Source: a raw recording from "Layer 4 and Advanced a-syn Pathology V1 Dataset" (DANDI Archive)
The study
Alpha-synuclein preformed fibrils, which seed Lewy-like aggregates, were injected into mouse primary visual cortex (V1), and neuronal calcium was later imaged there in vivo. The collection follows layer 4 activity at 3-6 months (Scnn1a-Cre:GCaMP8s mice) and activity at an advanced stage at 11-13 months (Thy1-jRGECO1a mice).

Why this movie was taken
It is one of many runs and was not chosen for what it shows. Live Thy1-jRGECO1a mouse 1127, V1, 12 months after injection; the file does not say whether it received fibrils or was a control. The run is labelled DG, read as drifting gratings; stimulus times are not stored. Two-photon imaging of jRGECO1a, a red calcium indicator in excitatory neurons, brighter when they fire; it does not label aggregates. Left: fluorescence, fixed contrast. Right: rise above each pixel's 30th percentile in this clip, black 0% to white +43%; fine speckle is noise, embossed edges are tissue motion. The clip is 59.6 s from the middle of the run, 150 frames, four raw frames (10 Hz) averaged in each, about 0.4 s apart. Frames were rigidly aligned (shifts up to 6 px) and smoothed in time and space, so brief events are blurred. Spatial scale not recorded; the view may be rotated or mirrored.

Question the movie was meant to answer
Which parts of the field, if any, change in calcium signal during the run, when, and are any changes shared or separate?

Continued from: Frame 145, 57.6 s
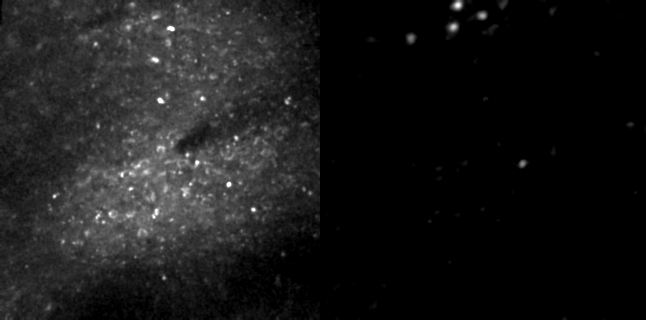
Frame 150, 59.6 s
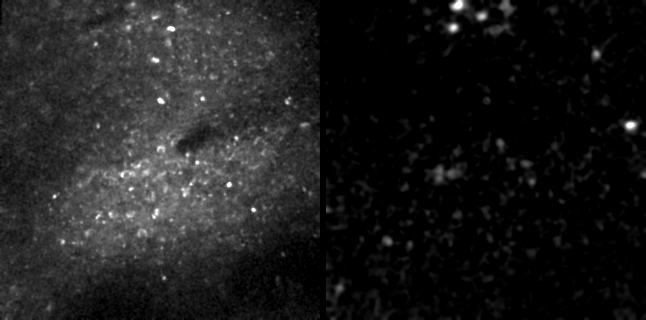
The network is recruited once more, with individual neurons leading and the neuropil following. Several band sites brighten by 58.0 s over a near-empty field, and a weak, patchy jRGECO1a rise spreads by 58.4 s, peaks near 58.8 s, only regaining baseline, and is easing by 59.6 s. It comes about midway through the 4 s cycle, as the 46.8 s rise did, and may be a second phase of the same drive.

The band sites turn over: one low site peaks at 58.4 s and fades, while a close pair outlasts it. On the vessel's far side, the site that stayed bright from 40.4 to 45.2 s strengthens steadily from 58.0 to 59.6 s and matches a newly bright raw spot, suggesting sustained firing. The vessel profile widens, however, so refocusing may contribute.

The upper pair was not ending at 57.6 s: one partner rebrightens while the other briefly peaks and weakens. Overall, the clip shows shared rises about every 4 s over separately timed local firing. So regular a rhythm makes the gratings its likely driver, although their times are not stored; no part of the activity can be tied to pathology.

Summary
Excitatory neurons in V1 admit calcium when they fire; jRGECO1a brightens, then fades as calcium is cleared. Two layers of activity ran through this minute. Brief shared rises spread through the neuropil about every 4 s, peaking near 0.8, 4.8, 8.8, 11.6, 16.4, 20.4, 24.4, 28.4, 32.4, 36.8, 40.4, 44.4, 48.8, 52.8 (weak) and 56.4 s. Smaller rises, including 14.8, 46.8 and 58.8 s, fell about midway between. Peaks stood roughly 5-20% above baseline. Between them the field fell to or below baseline, most deeply near 3.6, 33.6, 53.6 and 57.6 s.

Over this, compact sites, some with ring-shaped somata, fired on their own schedules. Upper neurons were active at 18.8–20.8 s, different sites below the vessel led at 28.8 and 32.4 s, and an upper pair stayed bright from 50.0 s almost to the end. Tissue movement at 49.2 s changed the optical section, so the quiet just after it is not simply neuronal silence. The abrupt falls at 5.2 and 33.2 s left the cell pattern unchanged and lie within the sensor's speed in Thy1 mice (half-decay about 110-180 ms, PMC6181368), so they need no refocusing.

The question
Largely answered. Calcium signal changes both across the field and at separate sites. The shared change recurs about every 4 s. Another grating run in this mouse shows the same period, and its spontaneous run, recorded a month later, does not, so repeated visual stimulation is the likely driver; in other work V1 neuropil responds strongly and reliably to gratings (PMC5519560). The gain in raw fluorescence was about two to four times larger in sensor-rich than in dim tissue, so even stray screen light can be only a small part. Separate changes are also clear: local sites stand out over falling or quiet neuropil at 26.4, 38.0 and 57.6 s, with different members each time, and the site beyond the vessel stays bright while the field empties from 44.4 to 45.6 s. Focus changes limit the reading mainly around 49-53 s. Without stimulus times, behaviour or treatment identity, the movie cannot assign a rise to a particular grating, exclude arousal, or test alpha-synuclein. Steadily active cells could also be missed, since each pixel is its own baseline.

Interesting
1. Neighbouring cells take turns. One site below the vessel fires near 8.8, 16.8, 24.8, 28.8 and 57.2 s, its neighbour near 4.4, 20.8, 32.4 and 40.4 s; both keep to the same part of the 4 s cycle. This fits different tuning to changing gratings; local inhibition is also possible. I am fairly sure of the alternation and the timing, less of the cause. Repeated gratings with logged times would test tuning; silencing inhibitory cells would test inhibition.

2. Some sites are active for seconds, outlasting shared rises: the site beyond the vessel (40.4–48.8 s, with separate peaks near 40.8, 44.8 and 48.4 s) and the upper pair. Repeated firing explains the first better than slow clearance in stressed cells. Confidence is moderate for the pair, because it appeared as the optical section changed, and the upper-edge site active at 0.0 s returns at 59.6 s along with similar raw puncta, hinting at a returning focal plane. Volumetric imaging with a static second label, plus targeted recordings and fibril-free controls, would separate these.

3. The brightest raw puncta rise only about half as much as the tissue around them, so they look dark during shared rises. They may be lysosomal jRGECO1a, known to be bright and weakly responsive in V1 (PMC4846379), or lipofuscin, which would report degradation or ageing rather than firing. I am fairly sure much of their light does not report activity, unsure what they are. Spectral or lifetime imaging, then LAMP1 and phospho-synuclein staining of the same tissue, would help.

